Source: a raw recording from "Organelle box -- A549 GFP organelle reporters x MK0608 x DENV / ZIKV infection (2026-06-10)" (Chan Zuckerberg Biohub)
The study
Live human lung adenocarcinoma cells (A549), each well carrying one GFP organelle marker and one mCherry virus reporter, are filmed with or without dengue or Zika virus, and with MK-0608 (an inhibitor of viral genome replication) or its solvent DMSO.

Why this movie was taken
It is one field of many in a collection comparing drug and infection conditions. This well (02) is uninfected and has DMSO only, so it is a vehicle control; fields of one well may overlap. Top left: GFP-G3BP1, a stress granule marker (maximum projection, which may not span the cells' whole depth). Top right: label-free phase, one plane. Bottom left: mCherry reporter pAL17, a ZIKV translocation sensor; from general knowledge, not the record, such sensors sit in the endoplasmic reticulum and move into the nucleus once viral protease cuts them. Bottom right: merge, GFP green, mCherry magenta. Spinning-disk confocal, 0.352 µm per pixel. Only 4 frames, at 0, 6, 12 and 18 h after the first, so cells can move, divide or detach unseen. Fluorescence has gamma 0.7 and fixed contrast; the brightest parts can saturate. Bleaching, drift and focus are not corrected.

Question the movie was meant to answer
Without virus or drug, how are G3BP1 and the sensor distributed in the cells, and does either, or the cells themselves, change over 18 h?

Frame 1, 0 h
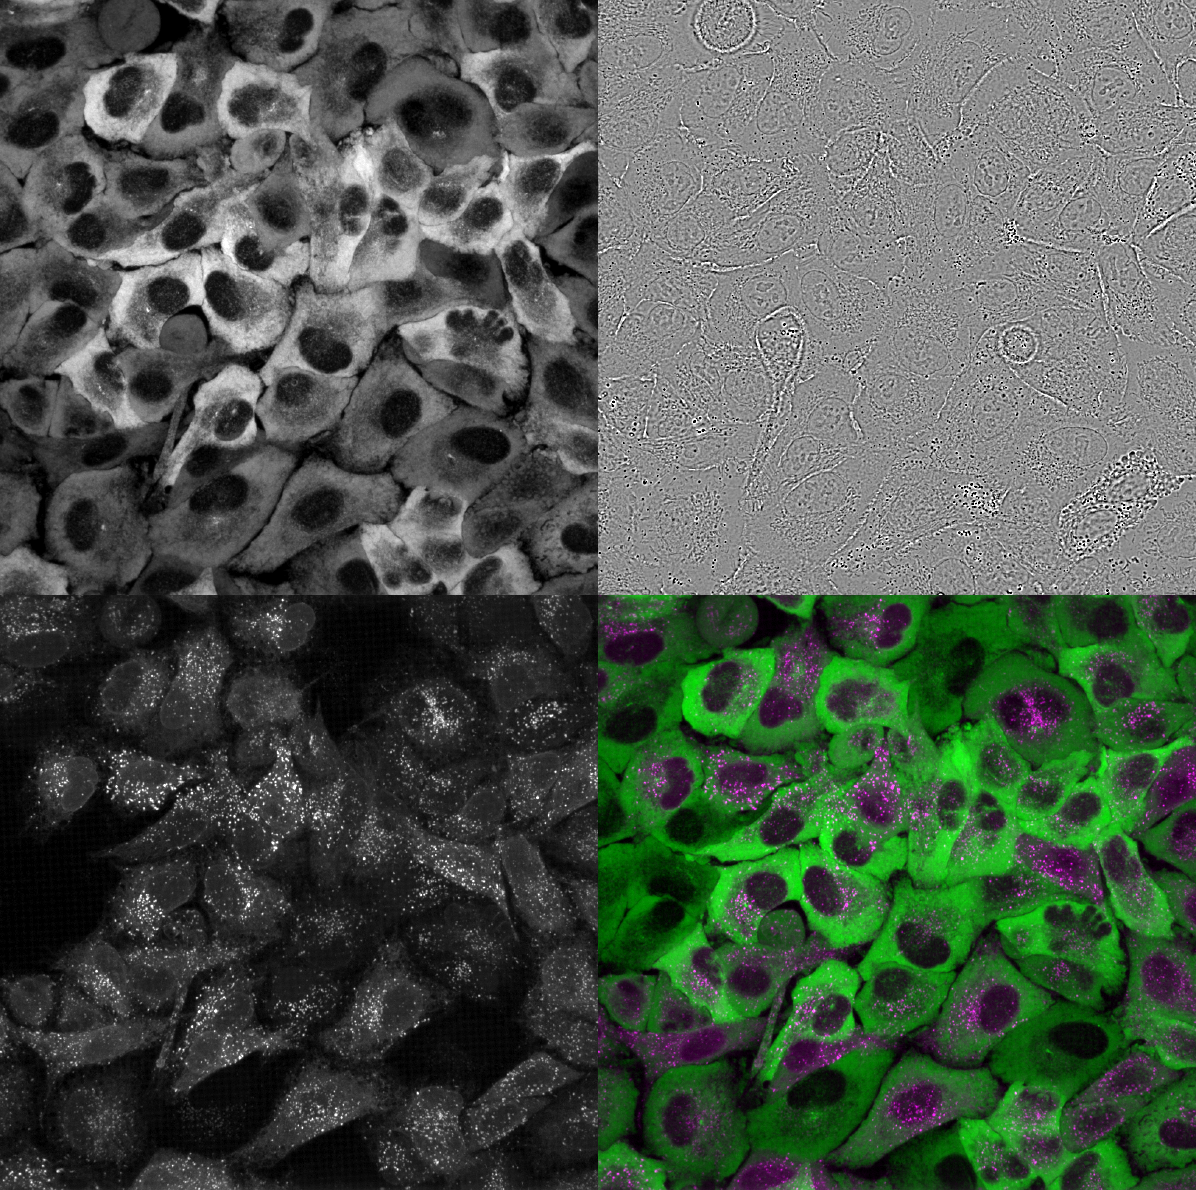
These A549 cells form a nearly confluent epithelial sheet, with no virus or drug to respond to. G3BP1 is an RNA-binding protein that, in other work, stays dispersed while translation runs normally; when stress stalls translation, mRNA released from polysomes lets it condense into stress granules (PMC10824102). Flaviviruses are known to interfere with this step (PMC6613768). The sensor should remain at the ER unless viral protease frees its reporter to enter the nucleus, so this well sets the baseline for both readouts.

The cells look largely unstressed: GFP-G3BP1 fills the cytoplasm and is excluded from nuclei, and only a minority of cells hold small specks near the nucleus, too sparse to call a stress granule response. Its level varies greatly between neighbours, probably reflecting unequal expression. The sensor varies independently and is nearly absent from some cells. It forms many cytoplasmic puncta, often clustered beside the nucleus, over a dim haze; these may be lysosomes holding acid-resistant mCherry, or aggregates. Some nuclei carry faint sensor signal, so weak nuclear signal alone cannot indicate infection here.

Several nuclei are indented, and one is strikingly lobed, suggesting past division errors. The sheet is also proliferating: one smooth, fully rounded cell has G3BP1 throughout except for a thin straight bar about 11 µm long, visible in phase too, with sensor puncta on either side. This is most likely a metaphase plate seen edge-on. A second rounded cell body tapers into a long tail in phase and shows no plate, so it could be detaching, crawling over its neighbours or entering division.

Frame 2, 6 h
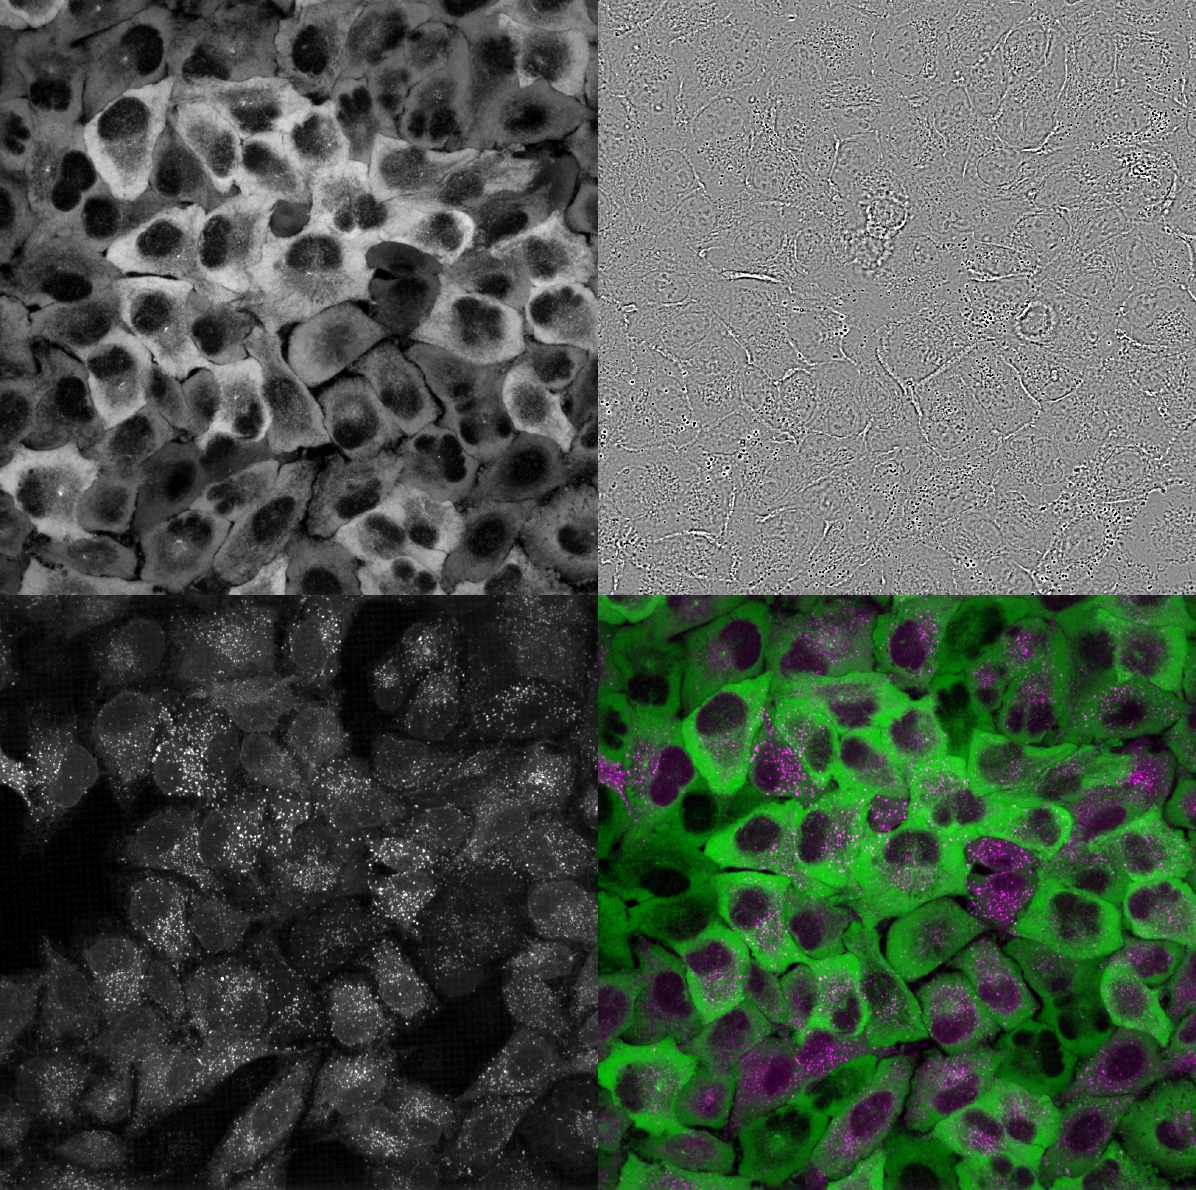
The uninfected sheet reorganises and gains cells over these 6 h without mounting a stress response. GFP-G3BP1 stays spread through the cytoplasm and out of most nuclei, with only one or a few specks beside the nucleus in some cells. The sensor remains in cytoplasmic puncta, and its faint nuclear signal does not rise, as expected without viral protease.

The cells have shifted and reshaped so much that few can be followed, though they are now more tightly packed: countable nuclei go from about 70 to about 83, which points to division, with migration adding to the change. Two adjoining cells share low G3BP1 and abundant sensor puncta, so they may be daughters of one similar cell seen nearby earlier. Just below them, two more sensor-rich cells with moderate G3BP1 lie side by side where one such cell stood, another probable daughter pair, although neither division was itself caught. The probable metaphase cell is gone from its place and its daughters cannot be identified; the tailed rounded cell is no longer recognisable either. One large cell now shows G3BP1 only slightly reduced at its centre and no clear nuclear outline in phase, so it may be entering mitosis, or cytoplasm may mask its nucleus. A small, rough-surfaced rounded cell sits among its neighbours, possibly dying.

Lobed or multiple nuclei are evident in many cells, so the strikingly lobed nucleus noted earlier was not exceptional; they arise here without infection.

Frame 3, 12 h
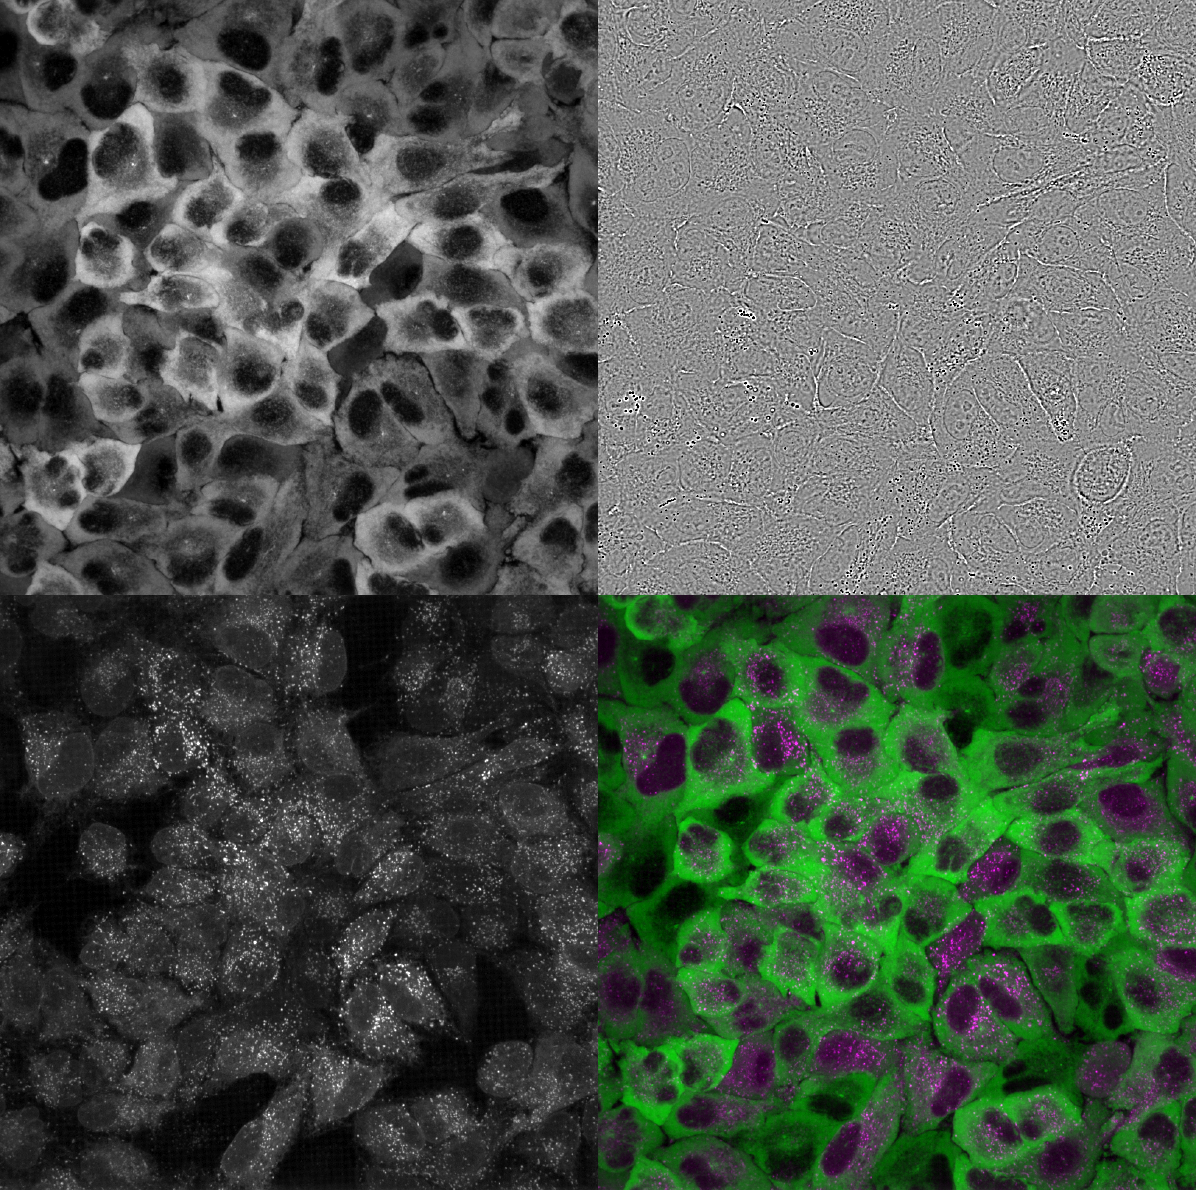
The uninfected sheet keeps rearranging and stays tightly packed, with both readouts at baseline. GFP-G3BP1 remains diffuse in the cytoplasm and out of most nuclei, and the few juxtanuclear specks have become fewer rather than growing into a stress granule response, suggesting that crowding and 12 h in vehicle do not trigger one. The sensor stays punctate, and its nuclear signal remains just below that of the cytoplasm beside the nucleus, so it shows no translocation.

Cells in the middle of the field are now smaller and closely packed, consistent with continued division. The two cells low in G3BP1 but rich in sensor puncta are probably those seen touching at 6 h; they have largely separated, with neighbours wedged between them, so cells still exchange places in this crowded layer. The other sensor-rich pair has instead stayed together, and so has a brighter pair lower in the sheet. The sensor-rich pair now looks almost like one cell with two nuclei, but phase shows a border between them, a warning that some apparent binucleate cells here are close neighbours.

The small, rough rounded cell is no longer recognisable. Elsewhere, a newly rounded cell with low G3BP1 and abundant sensor shows G3BP1 dimming toward its middle rather than a sharp nuclear gap, and no nuclear outline or plate in phase. Mitosis is possible, but so is detachment, or a nucleus partly masked by overlying cytoplasm.

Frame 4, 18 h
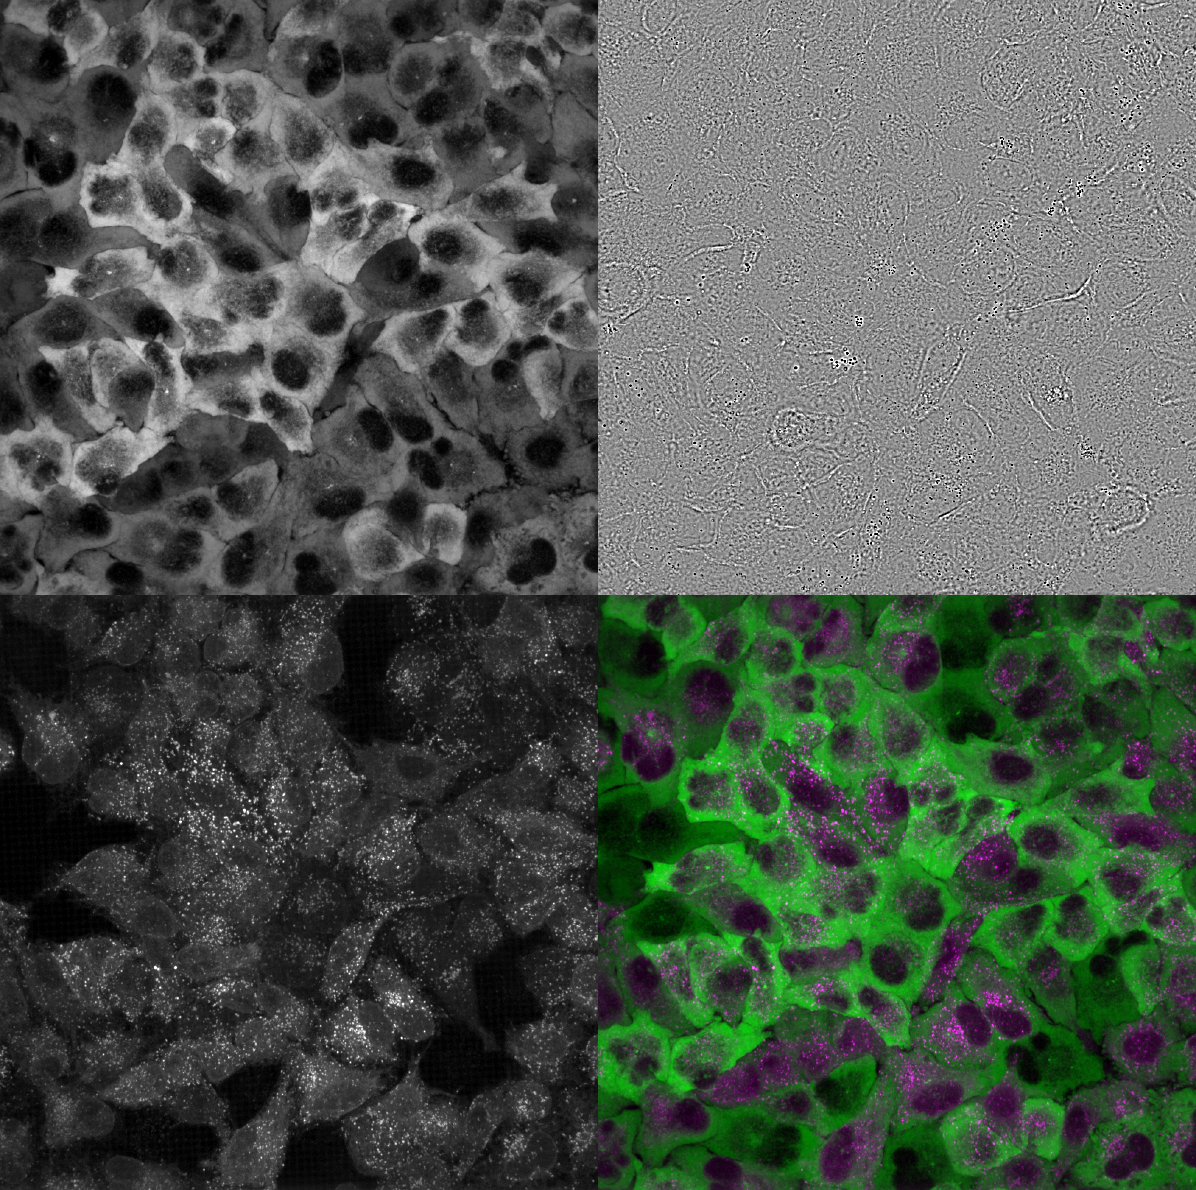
The uninfected sheet ends the 18 h still rearranging, with neither readout leaving baseline. GFP-G3BP1 remains diffuse in the cytoplasm and out of most nuclei, with isolated specks near the nucleus in a minority of cells, so vehicle and crowding have not produced a visible stress granule response. The sensor stays in cytoplasmic puncta. Its haze is slightly brighter than at the start, but in nucleus and cytoplasm alike, so nothing suggests release into nuclei, and cells nearly lacking it persist.

Cells continue to squeeze past and over one another. Of the two cells low in G3BP1, the upper probable one has become rounder and now overlaps a neighbour with its own nucleus. The lower shows only as a sliver in G3BP1, yet its sensor and its raised edges in phase outline a fuller spindle, so brighter neighbours probably cover part of it in the projection. The brighter pair lower in the sheet has now largely come apart, with a dimmer cell between them, while the other sensor-rich pair still lies side by side. Other low-G3BP1 cells lie among the bright central group, as some already did at 12 h.

A partly raised cell with weak G3BP1 and a central cluster of sensor puncta now lies about 12 µm from where the rounded cell stood at 12 h. It could be that cell respreading or a different one, and it shows no sign of a plate. Lobed or multiple nuclei persist, reinforcing that they need no infection.

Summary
A549 cells here form a nearly confluent epithelial sheet with no virus or drug to respond to. In other work, G3BP1 stays dispersed until stalled translation releases mRNA, which lets it condense into stress granules (PMC10824102). A ZIKV sensor should reach the nucleus only after viral protease cuts it. At 0 h, GFP-G3BP1 fills the cytoplasm and is largely absent from nuclei, while the sensor forms cytoplasmic puncta over a dim haze that extends into some nuclei. Both patterns persist at 6, 12 and 18 h. The cells themselves change more. One rounded cell at 0 h holds a probable metaphase plate about 11 µm long, and by 6 h countable nuclei have gone from about 70 to about 83. At two places a single sensor-rich cell at 0 h is replaced by two alike at 6 h, probably daughters. The low-G3BP1 pair is parted by neighbours by 12 h and still apart at 18 h, while the other pair stays together, so some cells exchange places and others do not. Other rounded cells remain ambiguous: mitotic, dying or detaching.

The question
The movie answers this partly. All four frames show GFP-G3BP1 diffuse in the cytoplasm with only isolated juxtanuclear specks, which become fewer. Nuclear sensor signal stays at about 0.9 of the signal beside the nucleus throughout, so neither distribution shifts toward a stress or infection pattern. In two vehicle-treated ZIKV fields of the same collection, by contrast, G3BP1 specks multiply several-fold by 12 h and the typical nuclear ratio rises well above 1, so the same readouts can respond. The cells do change, dividing, rearranging and packing more tightly, most clearly between 0 and 6 h; nuclei become hard to count later as cells overlap. The 6 h gaps could hide brief stress granules, mitoses and deaths, and uncorrected bleaching and focus leave slow intensity changes, including the small rise in sensor haze and the loss of specks, uncertain. Without an untreated well, whether vehicle itself has an effect cannot be judged.

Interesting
1. Many cells have lobed or multiple nuclei, clearest from 6 h. Past division errors, or overlapping cells in the projection, could explain this; one apparent binucleate cell at 12 h proved to be two neighbours with a border in phase. I am confident of the shapes but not the cause. A DNA and lamin stain with filming every few minutes would test it, alongside parental A549.

2. Sensor puncta cluster beside many nuclei throughout, unlike a plain ER network. They may be lysosomes, since mCherry resists acid quenching and persists there in other work (PMC3931630), or aggregates. I am confident of the puncta and moderately so of lysosomes. LAMP1 and ER co-labelling and lysosomal inhibition would distinguish these.

3. Single G3BP1 specks lie near some nuclei at all times. They could be small condensates, GFP aggregates or protein near the centrosome. Confidence in any of these is low. Pericentrin, PABP and poly(A) RNA staining would help, as would cycloheximide, which should dissolve true stress granules. Arsenite would provide a positive control.

